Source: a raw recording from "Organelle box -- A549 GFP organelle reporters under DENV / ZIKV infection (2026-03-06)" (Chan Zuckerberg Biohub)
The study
Live A549 human lung adenocarcinoma cells, each well carrying one GFP-tagged organelle marker, were imaged every 6 h on a spinning-disk confocal in two uninfected control wells, a dengue-infected well and a Zika-infected well. For this marker there are 9 dengue, 8 Zika and 17 control fields.

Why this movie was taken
It is one field of the dengue well (C4) in a systematic collection, not chosen for what it shows; it may be uneventful. Left: GFP-tagged ATG101, a marker for autophagosome formation sites, as a maximum projection that may not span the whole cell depth (gamma 0.7, fixed contrast, brightest parts can saturate). Right: label-free phase reconstructed from brightfield, one plane. Four frames, at 0, 6, 12 and 18 h after the first; filming began a few hours after virus was added, exact delay and dose not given. 0.353 µm per pixel. No channel shows which cells are infected. No bleaching, drift or focus correction. Cells can move, divide or detach unseen between frames; fields of one well may overlap and are not independent replicates.

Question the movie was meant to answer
Do the distribution and brightness of GFP-ATG101, and the shape, number and arrangement of the cells, change over 18 h in a dengue-exposed well, and does this differ from control or Zika fields?

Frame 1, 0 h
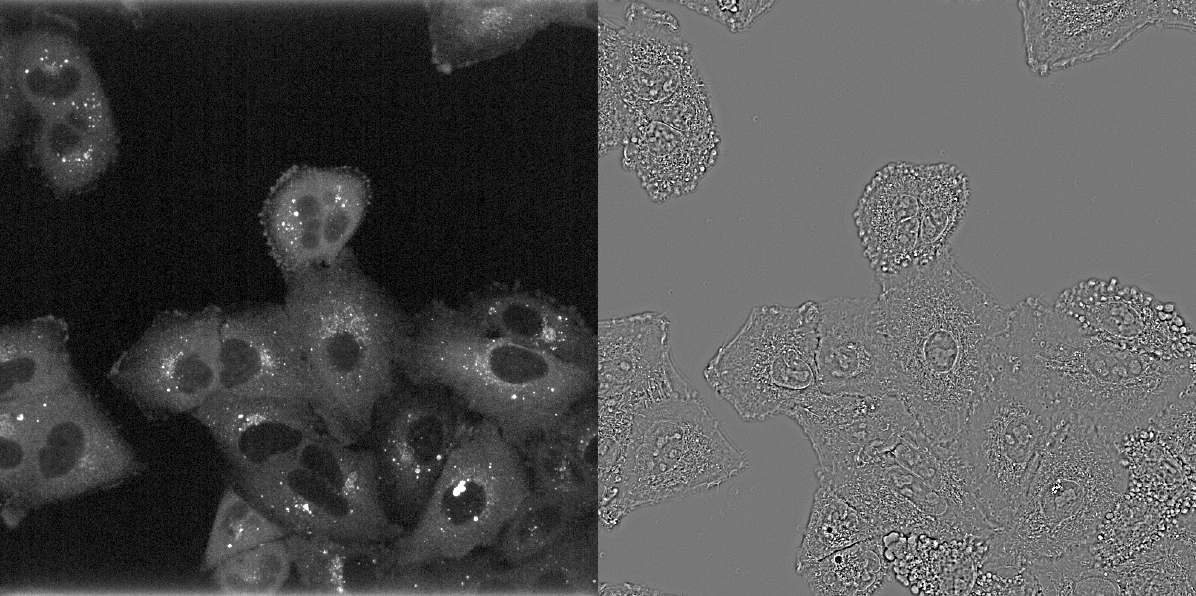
These A549 cells carry GFP on ATG101, which partners ATG13 in the ULK1 complex with FIP200. In other work, this complex idles in the cytosol, and starvation or organelle damage gathers it into puncta, often on the ER, where it starts building an autophagosome. Dengue replicates in invaginations of the ER and is reported to benefit from autophagy (PMC3185800), so the movie asks whether exposure redistributes ATG101 or harms the cells.

At this first time point, a few hours into exposure, most ATG101 is still a dispersed cytosolic pool that is largely kept out of the dark nuclei. Most cells also hold puncta clustered beside the nucleus: fine ones in the central cells, coarser and more separate ones at the island's tip and in the upper-left group. These could be initiation sites, but one snapshot cannot separate them from lysosomal autofluorescence or tagged-protein aggregates. One very bright body about 5 µm across, lying over a dense granular clump in phase, is too big to be a single site.

Most cells are flat and spread in a loose island with open space to move into. A few look stressed: a compact, knobbly-edged pair of cells sits at the tip, their nuclei pressed against a shared boundary, and cells at the right and lower edges carry dense blebs. Similar blebbed cells occur in uninfected fields, and nothing shows that these cells are infected, so this is a mixed starting state rather than a dengue effect.

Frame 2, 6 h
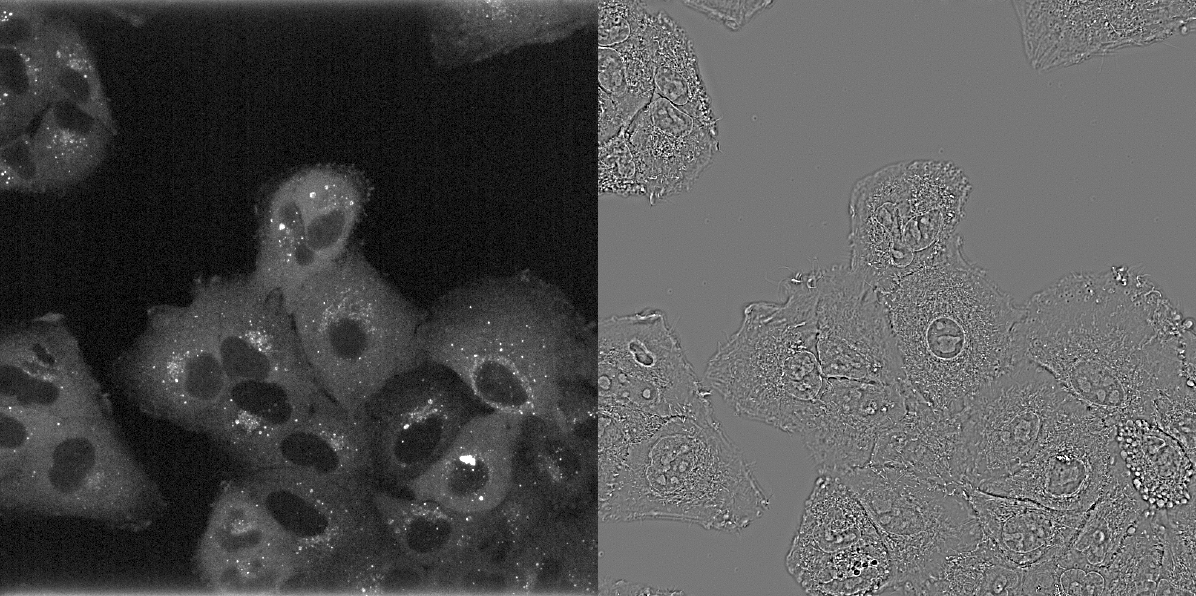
Over six hours ATG101 keeps its baseline arrangement: a dispersed, nucleus-excluding pool with fine puncta massed on one side of many nuclei. The central cell keeps its juxtanuclear arc and its right-hand neighbour its perinuclear rim, so neither shows wholesale recruitment to a new compartment. ATG13, the partner of ATG101, stays on a forming site for only about 3 minutes (PMC7138195), so these clusters could be sites that keep turning over in one region, or longer-lived lysosomes or aggregates. The very bright body beside one nucleus persists together with its granular phase clump, which favours an aggregate or lysosomal body over an initiation site.

The cells are motile and mostly spreading. The pair at the tip has flattened and lost much of its knobbly edge, and the upper-left cells are smoother, so those margins were at least partly reversible. At the right, the heavily blebbed cell is no longer in its place: the neighbour with the perinuclear rim has spread a broad sheet there, leaving only scattered blebs at the far edge. The blebbed cell may have moved out of view or detached, so this is not evidence of recovery. More nuclei now occupy the upper-left group, by migration or unseen division. In the left-hand group a small ATG101-excluding pocket with a sharp phase outline lies beside a nucleus, perhaps a vacuole or a gap between cells. Dense blebbing persists in a cell at the lower right, but no dengue-specific response is evident.

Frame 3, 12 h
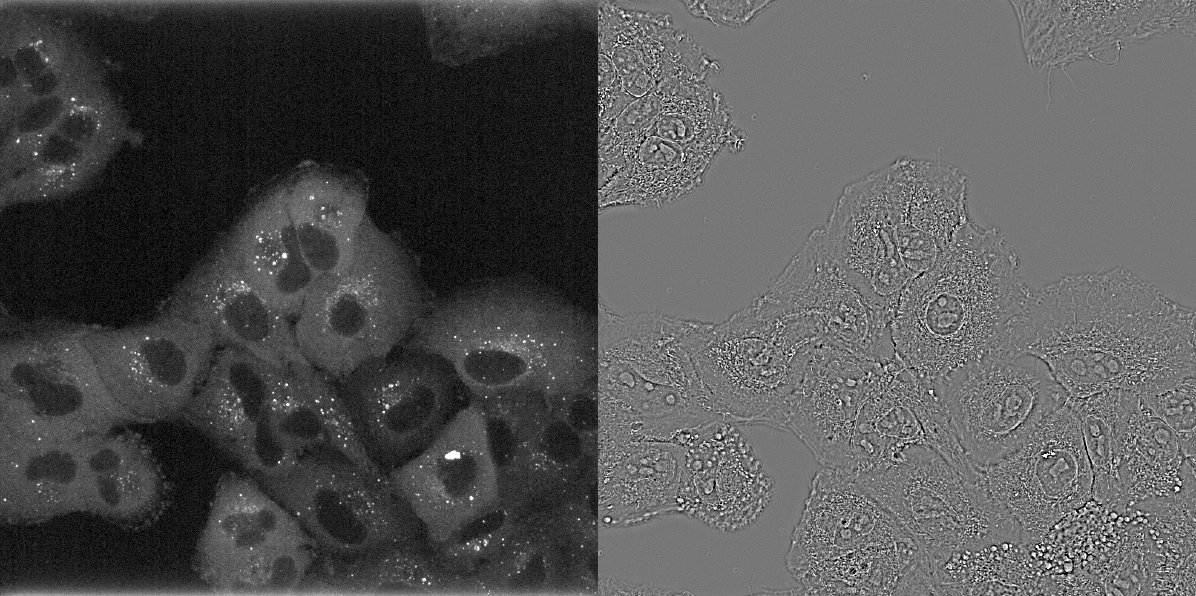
The cells keep migrating and spreading, and the island is knitting together. Two central cells have apparently moved their nuclei by some 13–17 µm, one toward the left-hand group and one toward the tip, and their broad sheets now bridge what was open substrate. The pair of cells at the tip has flattened further.

ATG101 stays mostly cytosolic and nucleus-excluding. In some cells of the central group the tight juxtanuclear clusters have given way to looser fields of separate spots, which are brighter but not larger than before. More or longer-lived initiation sites could do this, but so could dispersing lysosomes, cells changing places, or a focus shift. The brightest spots also strengthen over time in uninfected fields, so this need not be a virus response. The central cell keeps its fine perinuclear arc, so the change is not uniform, and the very bright body persists beside its nucleus, again favouring an aggregate or lysosomal body.

At the lower left, a blebbed cell with two nuclear profiles now stands where a smooth pointed margin lay, and a heavily blebbed cell lies at the lower edge, while other margins have smoothed. Stress therefore remains patchy, with no field-wide damage attributable to dengue.

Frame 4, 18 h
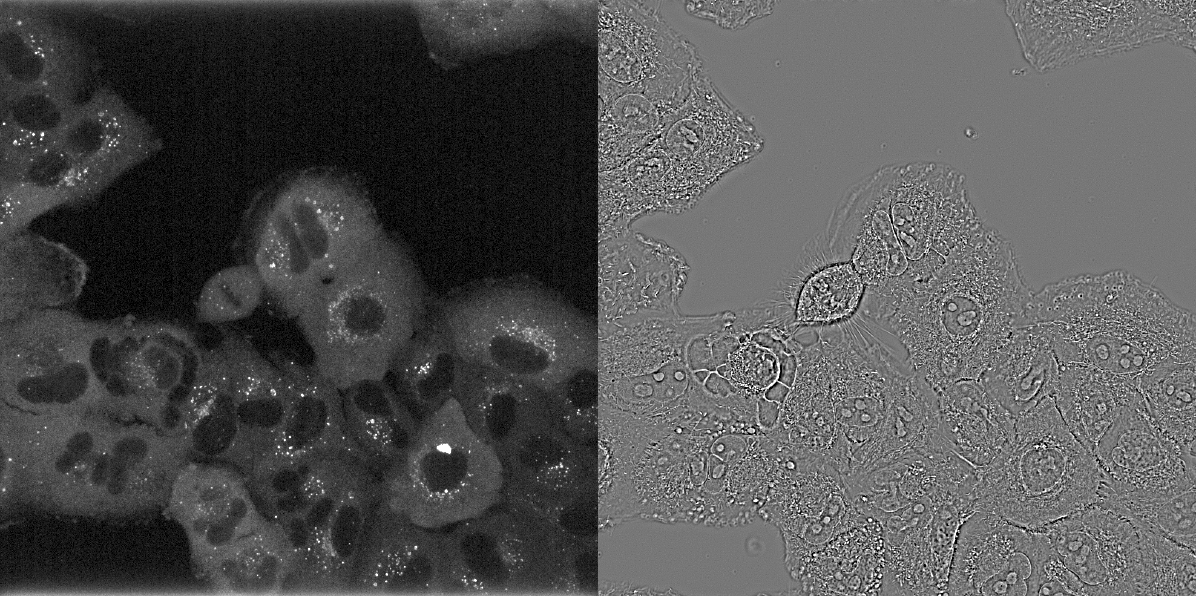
By 18 h one cell is in mitosis: beside the tip it has rounded up, still anchored by fine retraction fibres. It is probably the cell that bridged this spot as a spread sheet six hours before, because rounding has left open substrate in the sheet's place. Its ATG101 fills the cytoplasm around a dark central bar about 11 µm long, probably the metaphase plate, with only small scattered puncta. Work on ATG13 puncta found autophagosome initiation repressed in mitosis (PMC7138195), while another study reports that mitotic phosphorylation of ULK1–ATG13 promotes autophagy (PMC7282624). Rounding and Golgi dispersal could also break up a juxtanuclear cluster.

Next to it, where the other bridging cell lay, ATG101-excluding, probably fluid-filled compartments form a ring about 38 µm across, divided by thin septa, around a rounded body containing a nuclear profile and fine puncta. That cell has probably contracted, either swollen with vacuoles, perhaps macropinocytic or endolysosomal, or enclosed by a neighbour. Dengue could contribute, but one cell cannot show that.

Elsewhere the lower-left cells have smoothed their blebs and closed the gap to their neighbours, so that stress was again partly reversible, and a spreading cell at the left edge now nearly links the upper-left and left-hand groups. Separate bright spots persist in some cells beside fine perinuclear clusters in others, and the very bright body remains. ATG101 shows no uniform redistribution.

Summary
ATG101 partners ATG13 in the ULK1 complex, which idles in the cytosol until it gathers at sites where autophagosomes begin. From 0 to 18 h most ATG101 stayed cytosolic and largely outside the nuclei. Puncta clustered beside many nuclei. These may be initiation sites that turn over repeatedly, but lysosomal autofluorescence or aggregates remain possible without a second marker.

Fine perinuclear clusters and coarser, separate spots coexisted from the start. At 12 h some central-group cells carried looser, brighter spots, and the mix remained at 18 h. Recruitment, lysosome changes, cell exchange or focus could each explain it.

The cells behaved as a motile epithelial island. Blebbed margins smoothed on the tip pair by 6–12 h, and those seen at the lower left at 12 h smoothed by 18 h; a blebbed cell at the right disappeared from its place by 6 h and its neighbour spread there. Two central cells bridged the left and central groups by 12 h. By 18 h one had probably rounded into mitosis, reopening a gap, and the other had probably become the vacuole-ringed body. I saw no widespread rounding or loss of cells.

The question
This movie answers the question partly. ATG101 kept the same broad arrangement in all four frames: its median level in cells stayed within about 5%, and spot density showed no sustained rise. The looser, brighter spots at 12 and 18 h affect only some cells, and the brightest spots also strengthened in three control fields. Cell-covered area rose from about half to 0.62 of the field, with little gain after 12 h, and the mitosis shows that at least one cell still cycles. Three control fields grew more (from 0.50–0.57 to 0.75–0.82) and one other dengue field similarly little (0.56 to 0.70), but a few fields with different starting layouts, from one dengue well, cannot assign this to virus. ATG101 level and spot density were also similar in those controls and in one Zika field. Dengue is therefore not separated from control or Zika here: infected cells are unmarked, and effects in a few cells or after this window could be missed.

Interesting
1. ATG101-excluding compartments ring a rounded, nucleus-containing body at 18 h, where a spread cell lay at 12 h. This could be entosis (one cell inside another) or macropinocytic or endolysosomal swelling. One Zika field held comparable cells at 18 h and I saw none in three control fields, too few to link it to infection. I am confident in the structure but not its cause. Membrane dye, LAMP1, dextran uptake, dengue antigen and imaging every few minutes would separate these.

2. A very bright ATG101 body about 5 µm across stays beside what appears to be the same nucleus throughout, over a dense granular clump in phase. It is probably an aggregate or lysosomal body, because ATG13 stays on a site for only about 3 minutes (PMC7138195); confidence is moderate. Photobleaching recovery, p62, ubiquitin and LAMP1 staining, and untagged cells for autofluorescence would test this.

3. Blebbed cells with closely paired nuclei, at the tip and upper left at 0 h and the lower left at 12 h, later flatten. Some may be daughters respreading after division rather than virus-damaged cells, and blebbed cells also occur in control fields. Confidence in the division origin is low, since post-mitotic blebbing usually ends sooner than the 6 h interval. Frequent imaging with a histone marker, death dye and dengue antigen would decide.

